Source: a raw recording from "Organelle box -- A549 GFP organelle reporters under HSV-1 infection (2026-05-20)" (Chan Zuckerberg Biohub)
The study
Live A549 human lung adenocarcinoma cells, each well carrying one GFP-tagged organelle marker, are left uninfected or given mCherry-tagged herpes simplex virus 1 (HSV-1) at MOI 3 and imaged by spinning-disk confocal every 3 h.

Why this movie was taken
It is one of 16 infected fields (well B2) filmed with the Golgi marker GOLGA2; 9 uninfected fields (well A2) are the control. It was not chosen for what it shows and may be uneventful. Four panels show one field: top left, GFP-GOLGA2 (maximum projection, which may miss part of the cells' depth); top right, label-free phase; bottom left, viral mCherry, which fills infected cells; bottom right, Hoechst (DNA). The last three are single planes. There are 8 frames, at 0, 3, 6, 9, 12, 15, 18 and 21 h after virus addition; 0.349 µm per pixel. Contrast is fixed, gamma 0.7, and the brightest parts can saturate. Bleaching, drift and focus are uncorrected. Cells can move, divide or detach unseen between frames, and fields of one well may overlap.

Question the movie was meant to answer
Do the Golgi marker, cell shape, viral mCherry signal and nuclear DNA stain change over 21 h after virus addition, and if so when and in which cells?

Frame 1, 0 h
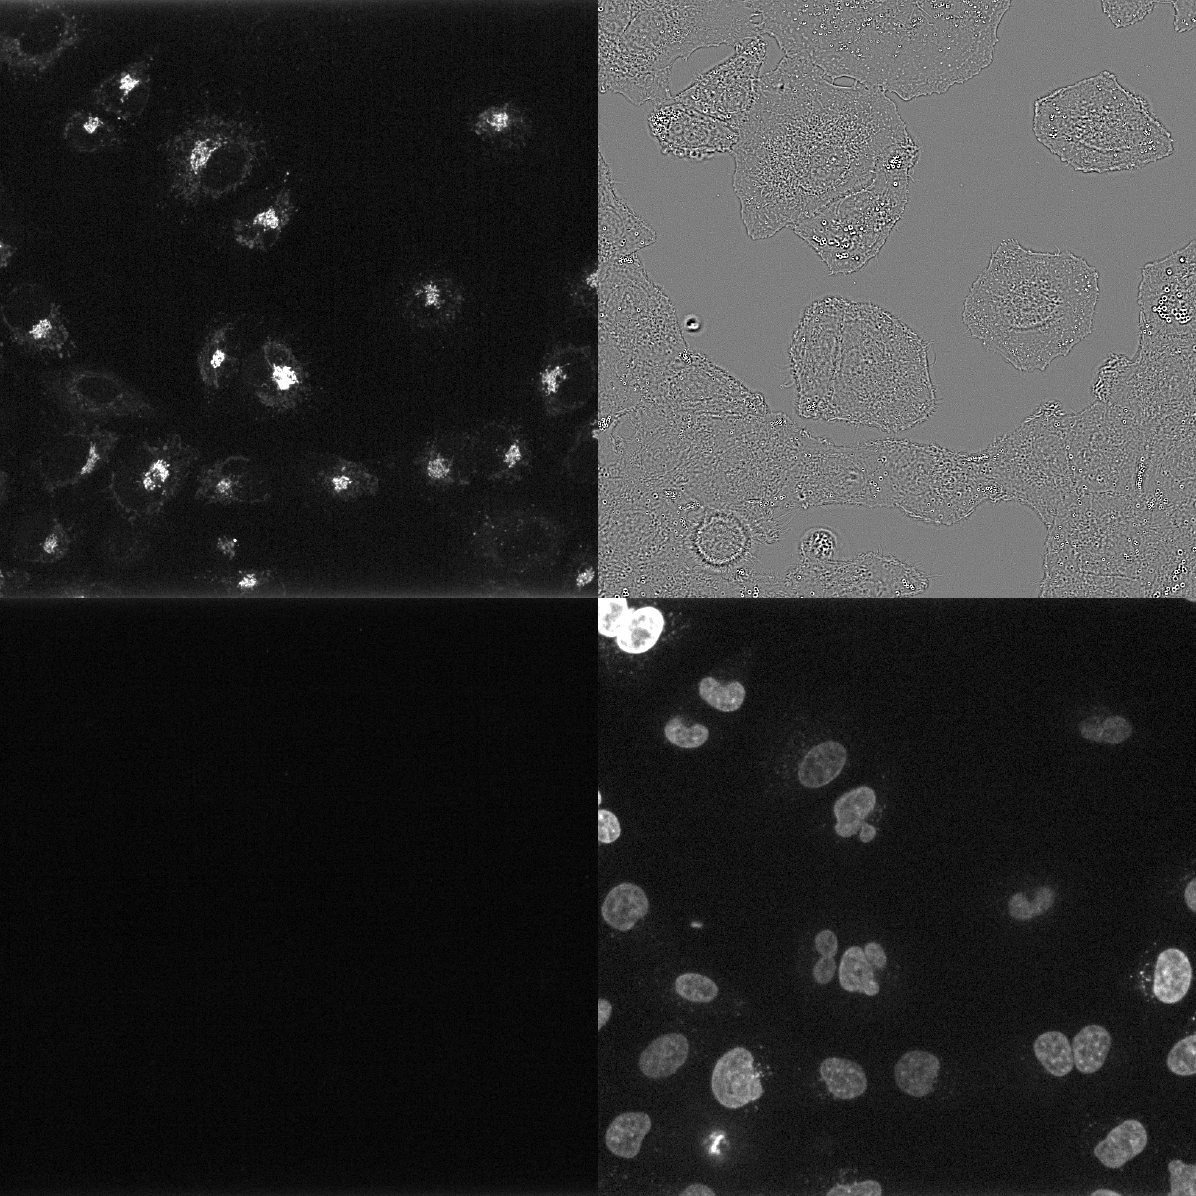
These A549 cells are in their pre-expression state: virus has just been added, and the mCherry channel is at background everywhere, as expected before any viral genome has reached a nucleus and been transcribed. GOLGA2 (GM130) is a cis-Golgi matrix protein that helps tether incoming vesicles and link stacks into a ribbon, which microtubules and dynein normally gather near the centrosome. Most cells show that arrangement, a compact, bright cluster beside the nucleus, often in a nuclear indentation; a few carry little reporter, so their Golgi will be hard to judge.

The phase panel shows flat, spread cells, some in a sheet and others in small islands or alone. Hoechst shows mostly interphase nuclei with textured chromatin. Several are lobed or have small satellite bodies, so irregular nuclei predate any viral effect. One rounded cell low in the field holds condensed chromatin and only faint, dispersed GOLGA2, fitting mitosis, when the Golgi normally disassembles. Dispersal alone therefore will not identify infection.

In other work, HSV-1 replicates its DNA in nuclear compartments, marginates host chromatin, rounds cells and fragments the Golgi, whose membranes it uses for glycoprotein processing and assembly. The test is whether Golgi and nuclear changes follow mCherry cell by cell.

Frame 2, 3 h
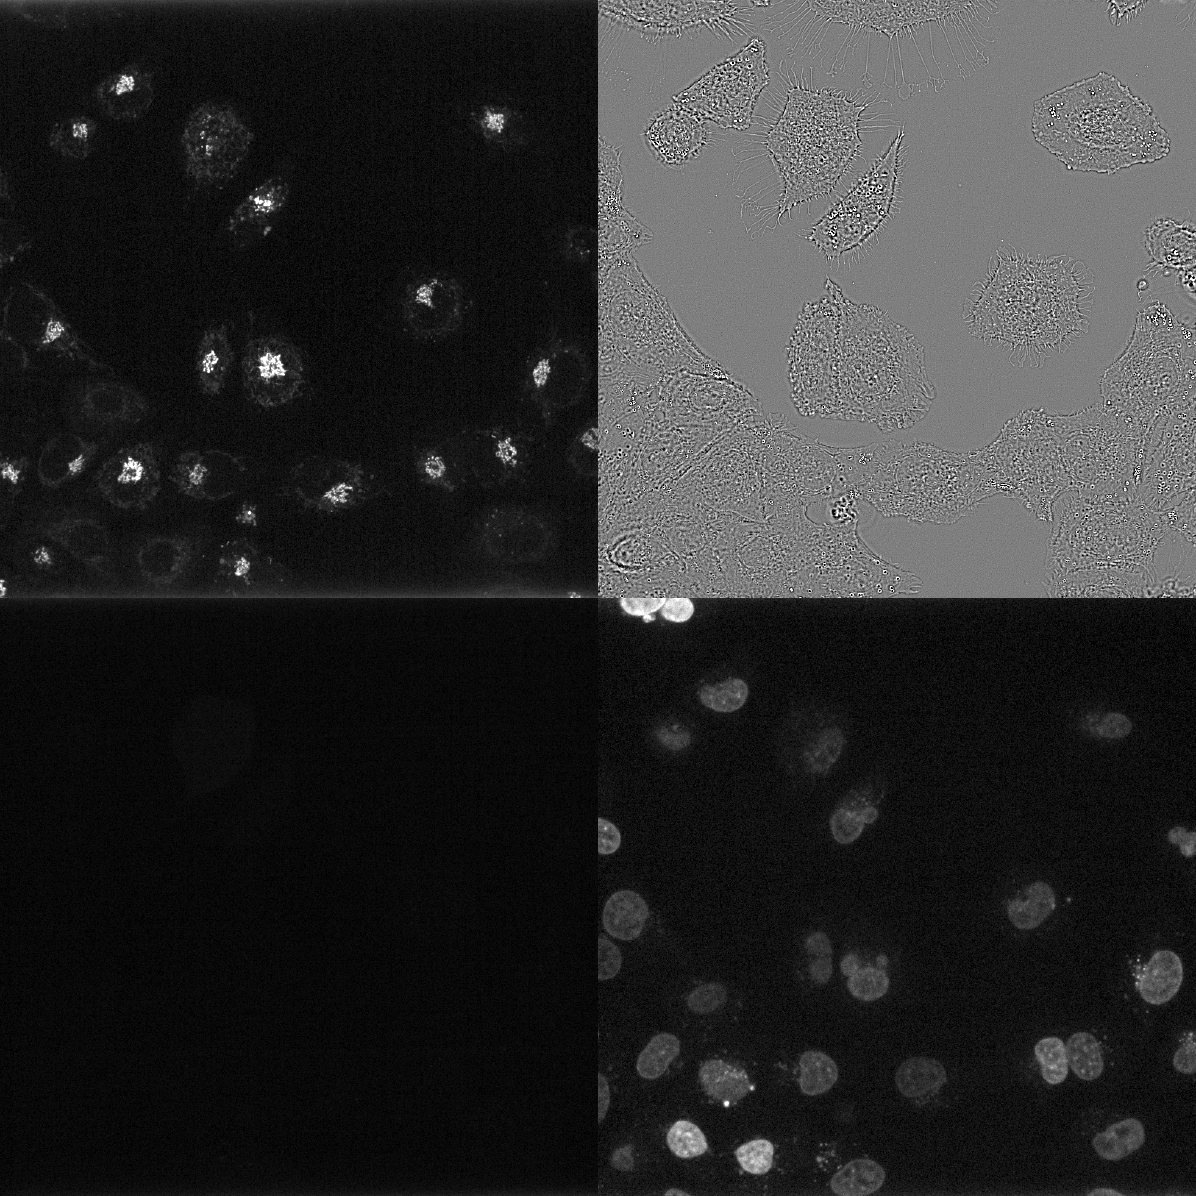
Viral gene expression has probably begun in a few cells. The upper-centre cell leads with a faint whole-cell mCherry signal, and its compact GOLGA2 cluster has broken into scattered puncta. It has also pulled in from a broad, spread shape, leaving retraction fibres that mark its old adhesions, so adhesion and cytoskeletal tension have changed. Its Hoechst signal is dimmer and blurred, but a thicker cell could lift its nucleus out of the single plane, and Hoechst also dims somewhat in uninfected fields.

Its neighbour has drawn into a spindle, and the right-of-centre cell has grown spiky margins with retraction fibres. Both carry a far weaker trace of mCherry, near the detection limit, and keep much of their Golgi clustered. A large cell at the top edge has retracted too, but its reporter cannot be read there. The upper-right cell and the central pair have neither contracted nor gained signal. Contraction thus appears close to the first detectable expression, and two uninfected fields show no such retraction over the same interval, so an effect of virus entry or early expression is likely, though a difference between wells is not excluded.

The mitotic cell has been replaced by two similar, bright nuclei in flat cells, supporting division. Their GOLGA2 is weak, as in the parent, so Golgi reassembly cannot be judged. Most other cells keep juxtanuclear Golgi.

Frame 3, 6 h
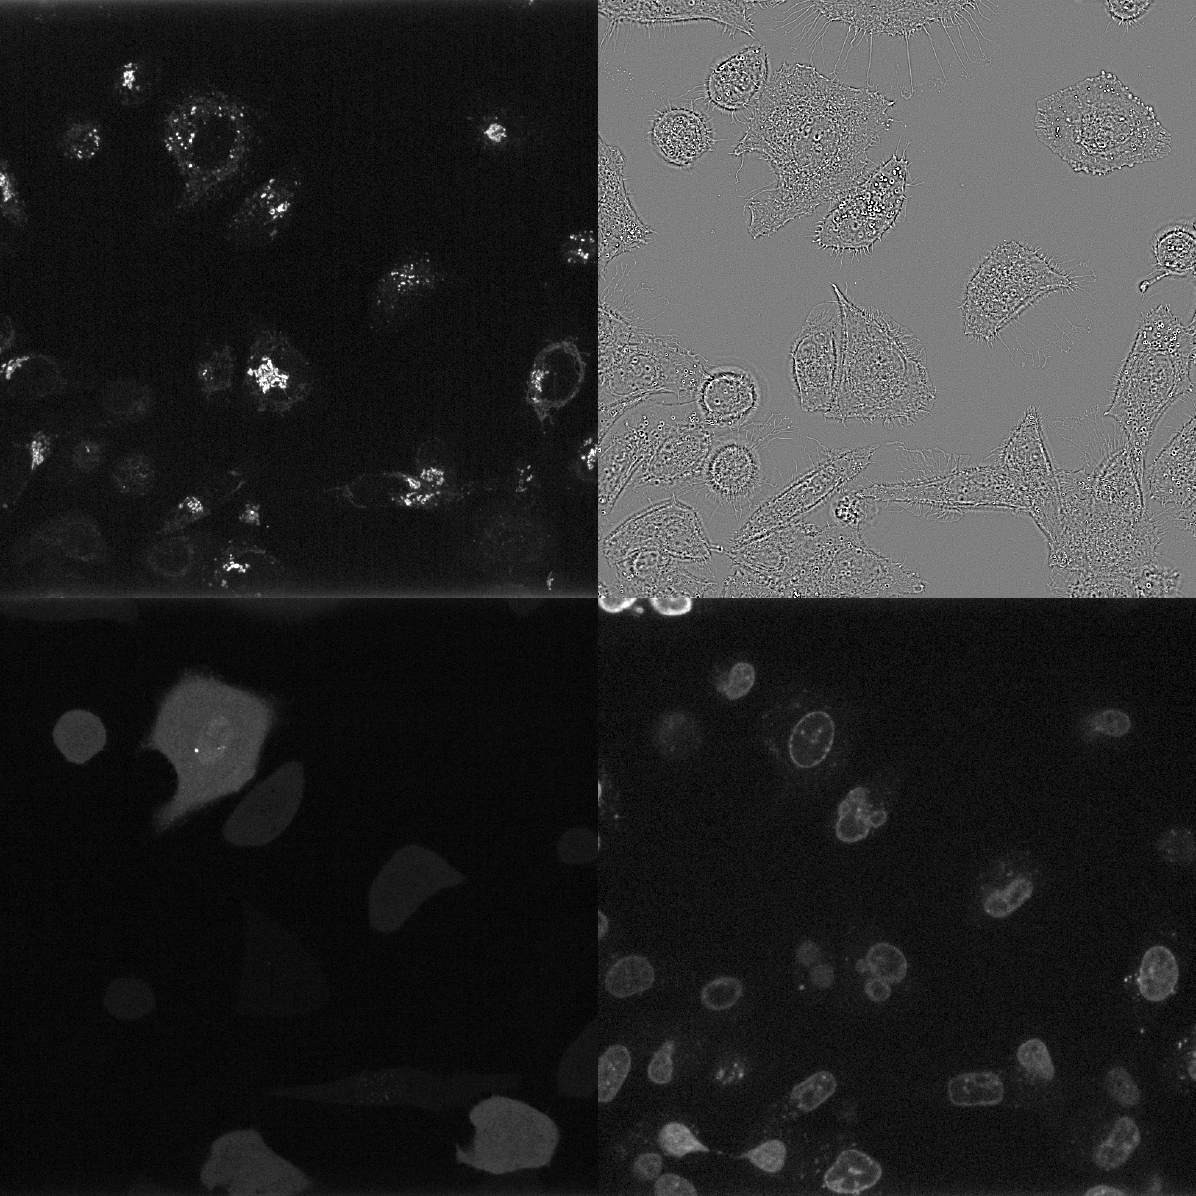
Infection now shows in about fourteen cells, counting those cut by the field edge, and unevenly, as expected when genome dose and entry time vary. The upper-centre cell leads: its mCherry has risen strongly, GOLGA2 lies in puncta around the nucleus, and Hoechst is concentrated at the nuclear rim. Chromatin there has probably been pushed aside by replication compartments. This cell has respread, so its earlier contraction was reversible.

Golgi breakup already accompanies weaker reporter elsewhere: the right-of-centre cell's single cluster has split into many puncta, as has that of the leader's small left neighbour, which has rounded. Other cells differ in order. The large central cell has faint mCherry but keeps a bright, clustered Golgi. Its small partner and a rounded cell in the left sheet show only faint GOLGA2 specks without clear mCherry; both have drawn in, so part of their Golgi may lie outside the imaged depth. Hoechst rims also appear where mCherry is faint or absent, so chromatin change may precede reporter. The mCherry-negative upper-right cell keeps its shape and compact Golgi.

The left sheet has opened as cells round or narrow. The daughter nuclei taper toward each other along a thin Hoechst thread, probably a chromatin bridge from faulty segregation.

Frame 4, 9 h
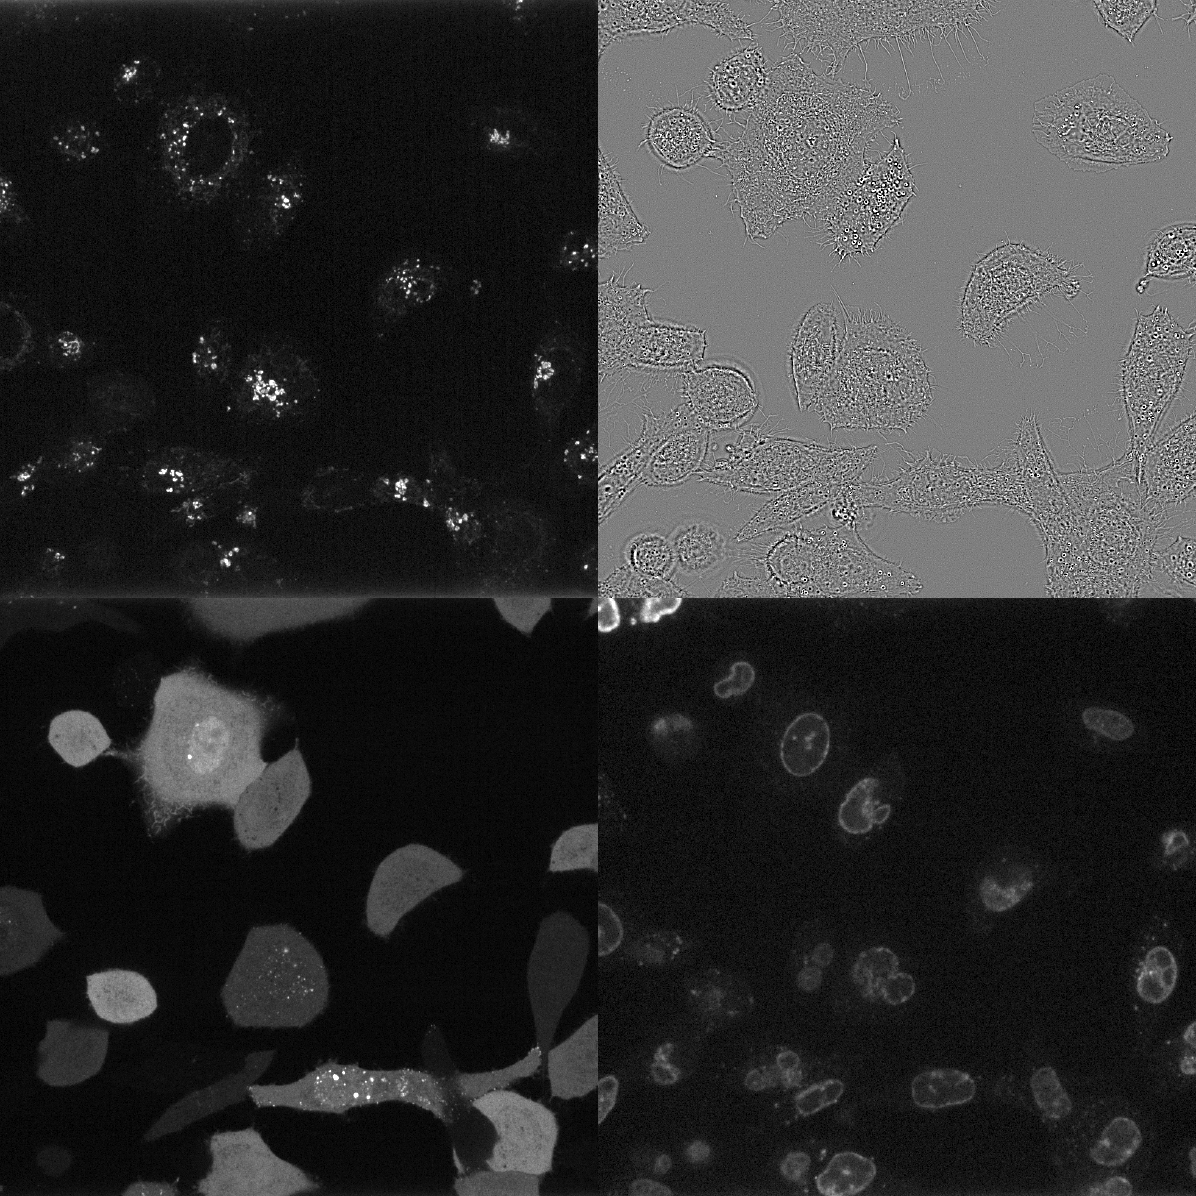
Viral gene expression has spread to most cells, showing that the population is infected out of step rather than resistant. The central cell and several on the left now carry clear mCherry, and earlier positives are much brighter. Golgi breakup advances as reporter rises: the leader's spindle neighbour now has mostly separate GOLGA2 puncta, the right-of-centre cell's puncta have spread a little further, and the central cell's cluster has begun to shed coarse pieces. The leader's puncta still encircle its rim-stained nucleus, where mCherry is modestly concentrated, at about 1.3 times the cytoplasmic level. Bright mCherry spots in the central and lower elongated cells mostly do not match GOLGA2, so they are probably endolysosomes or aggregates.

The central cell's partner remains mCherry-negative, yet its GOLGA2 now forms several separate puncta, so its ribbon has come apart without detectable reporter. The mCherry-negative upper-right cell keeps its shape and compact Golgi, arguing against a field-wide imaging artefact.

The chromatin thread is no longer visible. One daughter has probably rounded, with little GOLGA2 and no clear mCherry, while the other appears to stay flat; tracking across the gap is uncertain.

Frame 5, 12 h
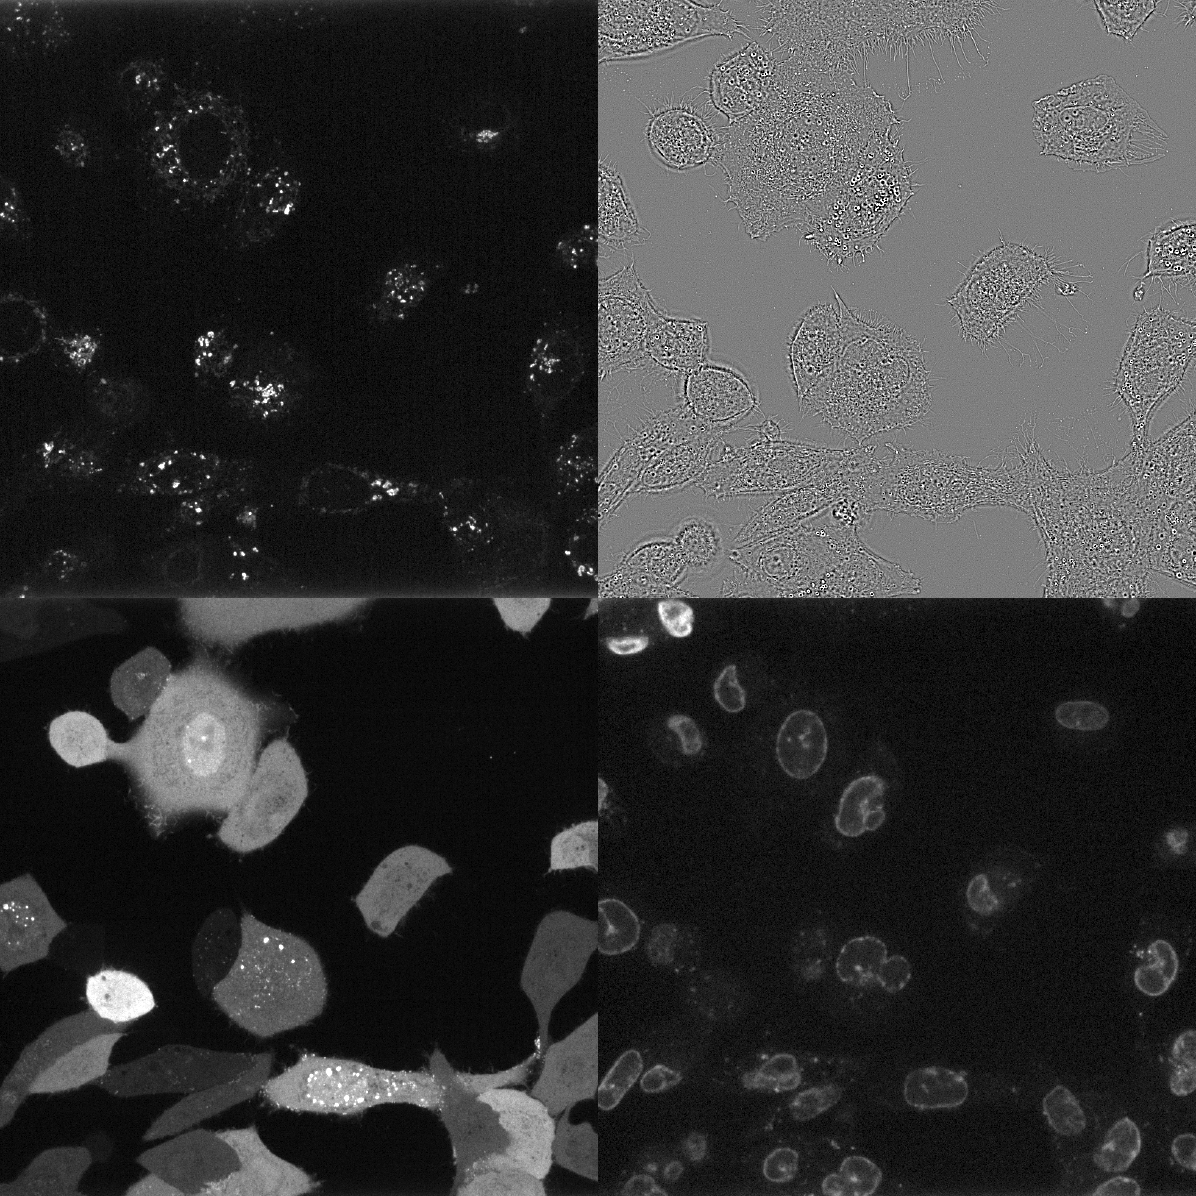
Infection is now close to field-wide. The small cell above the leader and the central cell's partner have turned mCherry-positive, as have more cells in the lower left. The small upper cell already had a Hoechst rim at 9 h with barely a trace of mCherry, strengthening the case that chromatin change can precede detectable reporter; its compact Golgi has loosened only now. The partner's GOLGA2 is already in separate puncta while its mCherry is still faint.

The upper-right cell remains mCherry-negative with a compact Golgi, but it has drawn back one pointed side, leaving retraction fibres. This resembles the leader's early contraction, so it may be the first sign of infection here, though ordinary motility could also explain it.

Golgi breakup has progressed. Clusters in the strongly expressing central cell, and in a lower-left elongated cell whose reporter is only emerging, have loosened into more scattered puncta, probably as ribbon links and microtubule-based gathering weaken; in other work the viral protein ICP0 dismantles microtubules (PMC2882321).

Expression rates differ. The rounded left cell brightens to near saturation with little shape change, so thickness alone is an unlikely cause, whereas the leader gains only about 40% and keeps its nuclear enrichment. A broader mCherry-filled bridge joins the leader to its left neighbour; contact or overlap could explain it, so fusion is unproven.

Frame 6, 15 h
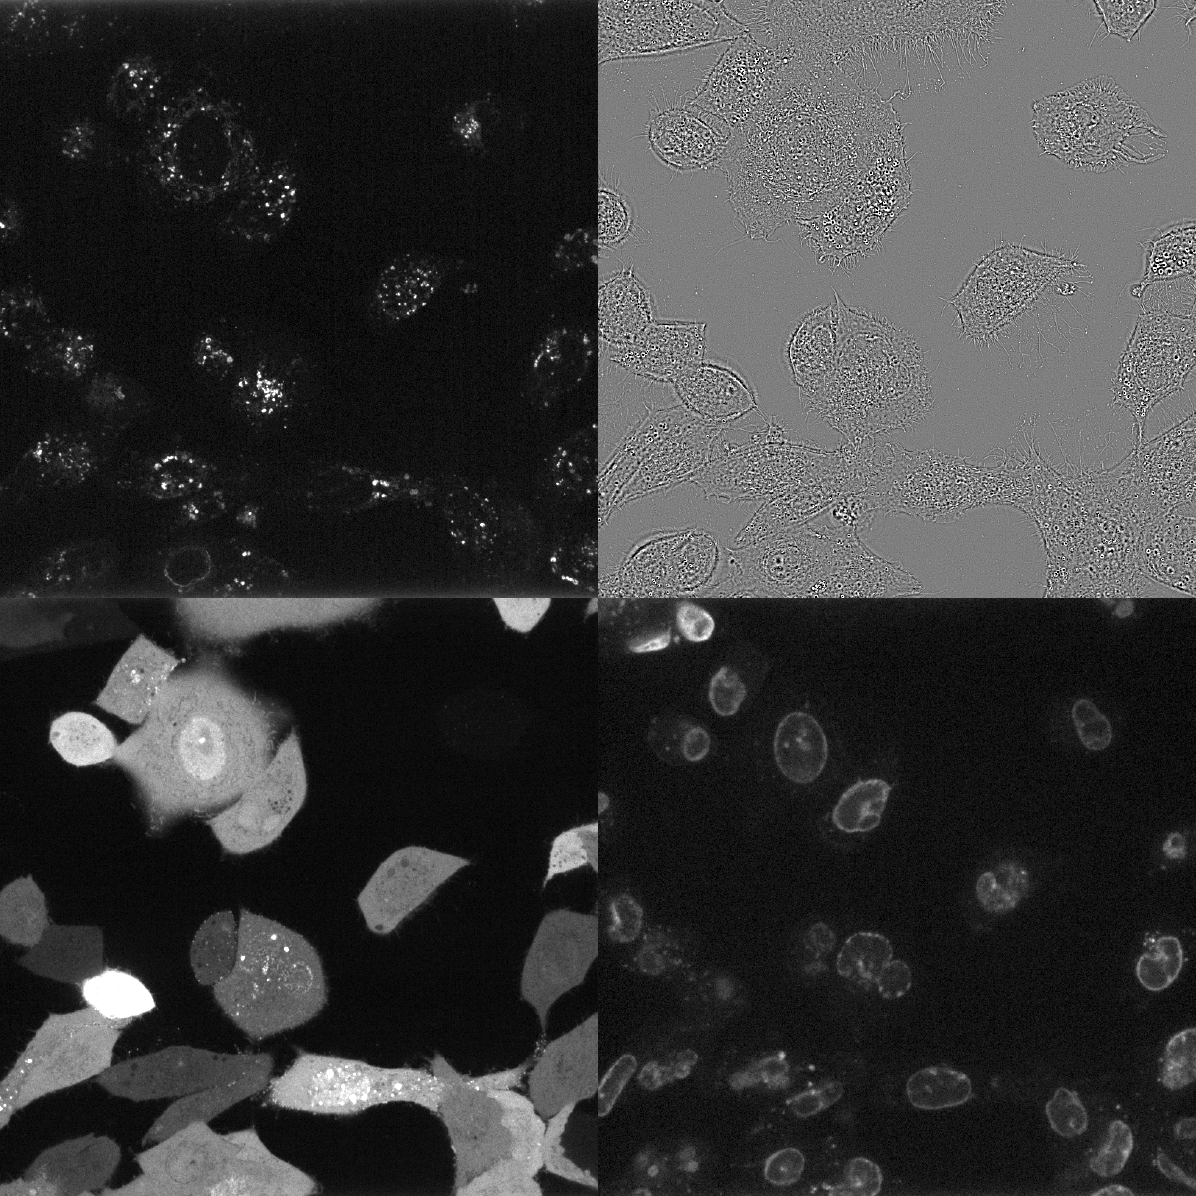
The last apparently uninfected cell is now probably entering infection: the upper-right cell shows mCherry just above background, and its compact GOLGA2 cluster has loosened into puncta. Its Hoechst is shifting toward the rim around dim interior domains, as if replication compartments were forming, and its pointed side stays retracted. Golgi and chromatin change are therefore visible by the time reporter is barely detectable, in contrast to the central cell, which kept a clustered Golgi when its mCherry first appeared.

The small cell above the leader brightens quickly, flattens against it and carries more numerous GOLGA2 puncta. The right-of-centre cell's Golgi has dispersed further into fine puncta. In the central cell, mCherry now outlines part of the nuclear rim and a patch of spots near the Golgi; a reporter-linked viral protein gathering on these membranes is one possibility, but the tag is unspecified.

The leader's bridge has narrowed to a pointed contact with a still-brighter neighbour, weakening the case for fusion. Two elongated lower-left cells no longer show a brightness boundary although two nuclear signals persist, so fusion, overlap or converging expression are all possible there.

